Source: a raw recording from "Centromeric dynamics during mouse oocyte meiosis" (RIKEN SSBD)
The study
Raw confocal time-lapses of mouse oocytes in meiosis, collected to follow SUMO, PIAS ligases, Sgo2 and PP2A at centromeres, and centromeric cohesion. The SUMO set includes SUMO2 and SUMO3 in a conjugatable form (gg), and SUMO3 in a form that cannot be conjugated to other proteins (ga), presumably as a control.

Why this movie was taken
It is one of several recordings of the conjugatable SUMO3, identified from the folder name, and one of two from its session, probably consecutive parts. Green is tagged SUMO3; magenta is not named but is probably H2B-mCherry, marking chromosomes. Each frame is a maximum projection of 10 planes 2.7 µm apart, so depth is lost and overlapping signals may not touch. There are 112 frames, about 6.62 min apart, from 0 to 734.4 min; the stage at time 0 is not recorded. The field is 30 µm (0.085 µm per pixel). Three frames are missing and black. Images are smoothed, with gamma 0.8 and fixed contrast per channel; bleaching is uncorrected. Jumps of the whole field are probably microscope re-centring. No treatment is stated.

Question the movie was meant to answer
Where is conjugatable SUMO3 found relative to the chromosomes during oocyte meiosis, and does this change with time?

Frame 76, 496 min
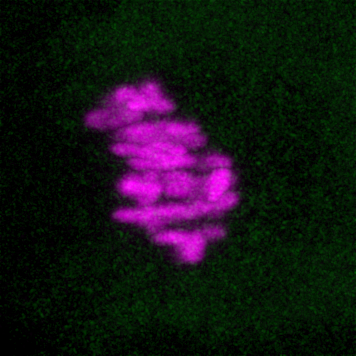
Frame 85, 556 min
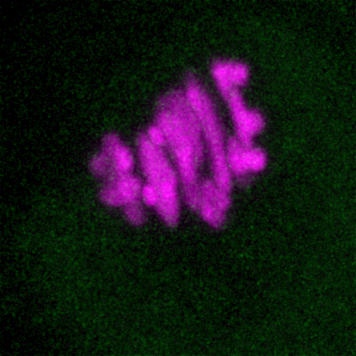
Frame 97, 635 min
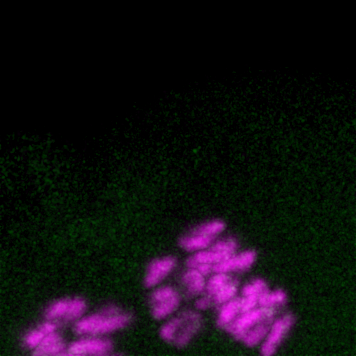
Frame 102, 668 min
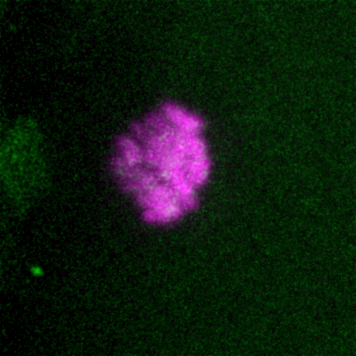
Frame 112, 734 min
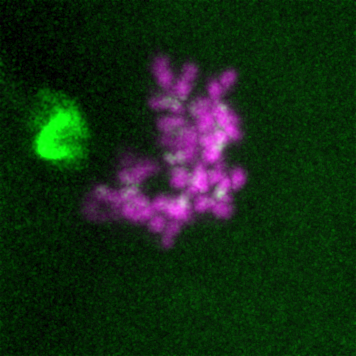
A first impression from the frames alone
SUMO3 loads strongly onto a midbody-like site only after the homologues have separated. Seen: no SUMO3 band lies between the sets at 635-648 min. A faint patch is present by 668 min, is clear at 688 min and is the brightest SUMO3 structure in the movie by 708-734 min. It contains no chromatin marker. Established: worm oocytes concentrate SUMO in the central spindle in early anaphase, and SUMO-modified RanGAP1 is known on mitotic spindles. Inference: this mouse oocyte may recruit SUMO3 late, as the midzone compacts or the bridge matures, perhaps for abscission, local protein turnover or quality control. An aggregate of overexpressed SUMO3 trapped in the bridge is the main rival. The patch enters from the field edge, so its first appearance could have been missed.

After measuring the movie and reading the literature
SUMO3 gathers late at polar-body division bridge
In three of three mouse eggs carrying attachable tagged SUMO3 and filmed through the first division, the tag was not seen in the gap between the parting chromosomes at first, but about half an hour later it built up brightly where the egg and its polar body join.

What is missing comes first. No midbody marker, no endogenous SUMO stain, and no non-conjugatable control with its bridge clearly in view at the right time were available. The accumulation is seen; midbody identity and conjugation are inferred; function is untested.

When a mouse oocyte finishes meiosis I it pinches off a polar body, leaving a bridge whose core is the midbody. In the main movie the sets are first apart at frame 97, and no SUMO3 band is seen in the visible midzone at 97-99. A chromatin-free patch is clear at 102, about 33 minutes later. It rises from 3.4 times cytoplasm at 103 to at least 10 times by 108, then its total signal falls somewhat by 112. The faint patch at 101 is by eye only, since its measured value equals noise. The patch holds almost no magenta. It looks like a hollow oval that becomes a crescent.

All three conjugatable-SUMO3 oocytes that divide in view do this. In L12 the bridge is in view without a band at first, and a crescent is measurable 33 minutes after separation. L17 gives the same interval, and there a lagging chromatin thread leads into the crescent. That makes drift from the field edge or a chance aggregate poor explanations for three cases.

Could projection or sampling make it? A maximum projection cannot create a several-fold bright body seen in three movies. It can superimpose the thread and crescent, turn tilt into a shape change, and, with 2.7 um planes and re-centring, shift apparent onset. Clipping hides the true peak, and one L17 frame at the key time is black. Shape change and exact timing are therefore weaker than presence.

The control is incomplete. The one dividing non-conjugatable oocyte, L8, shows no peak above 1.5 times the bright end of cytoplasm, against at least 3.3 in late frames of each conjugatable oocyte. But against median cytoplasm it scores 3.9-5.8 at 62-65, because a dark cleft lowers the median; a diffuse margin patch appears at 69-73; and its bridge is overlapped or outside the field when it matters. It hints at dependence on conjugation and does not show it.

SUMO at midbodies is already cited as known in somatic cells, where SUMOylated KIF4A aids abscission (PMC7390632). Mouse oocyte midbodies have a similar ring and cap (PMC10654508). Worm oocytes show the opposite order, early then lost (PMC6679583). Left as new is the late time course in three mouse oocytes, unless the unread source paper already shows it. I score it a new case of a known kind, of moderate interest.

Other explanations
1. Non-covalent recruitment, or trapping/local synthesis of any tagged protein at the midbody (about 25%). For: mouse meiotic midbodies are translationally active (PMC10654508); the ga control is incomplete. Against: no such build-up seen in L8. Untested: ga or tag alone with the bridge in view.
2. Aggregate of overexpressed SUMO3 in the bridge (about 13%). For: bright specks occur in all three gg movies. Against: same place and delay in 3 of 3, hollow ordered shape, growth in brightness at near-constant area. Untested: endogenous SUMO2/3.
3. Chromatin-poor polar body fragment or nucleus (below 3%). Against: magenta at background; polar body chromatin is separate in L12.
4. Late entry into the field or focal stack (about 4% as the whole cause). It could shift the onset in the main movie; against it, brightness rises after full entry, and L12 and L17 show the bridge before and after.
5. Bleed-through or display scaling (below 1%): patch has no magenta; contrast is fixed within a movie.

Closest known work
Nearest: PMC7390632 (opened), human U2OS cells: states that SUMO is known to accumulate at the midbody in cytokinesis and shows that KIF4A SUMOylation promotes abscission. Same modifier and site; somatic. What is left as new: the live time course in mouse oocytes, n = 3.
PMC10654508 (opened), mouse oocyte meiotic midbody: MKLP1-GFP at the midzone from anaphase onset, cap by early telophase (1:00), cap gone by 2:20, remnant persists. Same place, similar ring/cap shape; SUMO not described in the passages read.
PMC11496499 (opened), mouse oocyte SUMO-2/3 staining: midzone Aurora B at anaphase I lacks SUMO-2/3; fits the early absence; no telophase data in the passages returned.
PMC6679583 (opened), worm oocytes: spindle SUMO peaks in early anaphase and leaves in late anaphase; opposite order.
PMC4616058 (opened): SENP3 between separating chromosomes in mouse oocytes; no SUMO midbody in the passages returned.
PMC6138424 and PMC9194678: seen in searches, not opened.

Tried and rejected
Largest-bright-region detection failed in L12, L17 and L8: black background pulled the cytoplasm reference towards 0 and merged whole cells. Redone with linearised intensity and an in-cell reference. Even then several automatic peaks are specks or edge pixels and were discounted by eye: main 97-100 (edge and noise) and 102; L12 102-104 and 106; L17 103 and 108. The a check whole-field maxima for L12 105 and 107 and for L17 104-105 are also not at the crescent. The median-referenced ratio was rejected for L8 at 62-65 because of the dark cleft. The diffuse margin patch in L8 69-73 was considered as a control midbody; its brightness is within cortical cytoplasm (1.2-1.4x the 95th percentile), but a weak ga signal there is not excluded. SUMO2gg movies were not opened (five-movie limit). An onset of 20-33 min was narrowed to a clear signal at about 33 min.

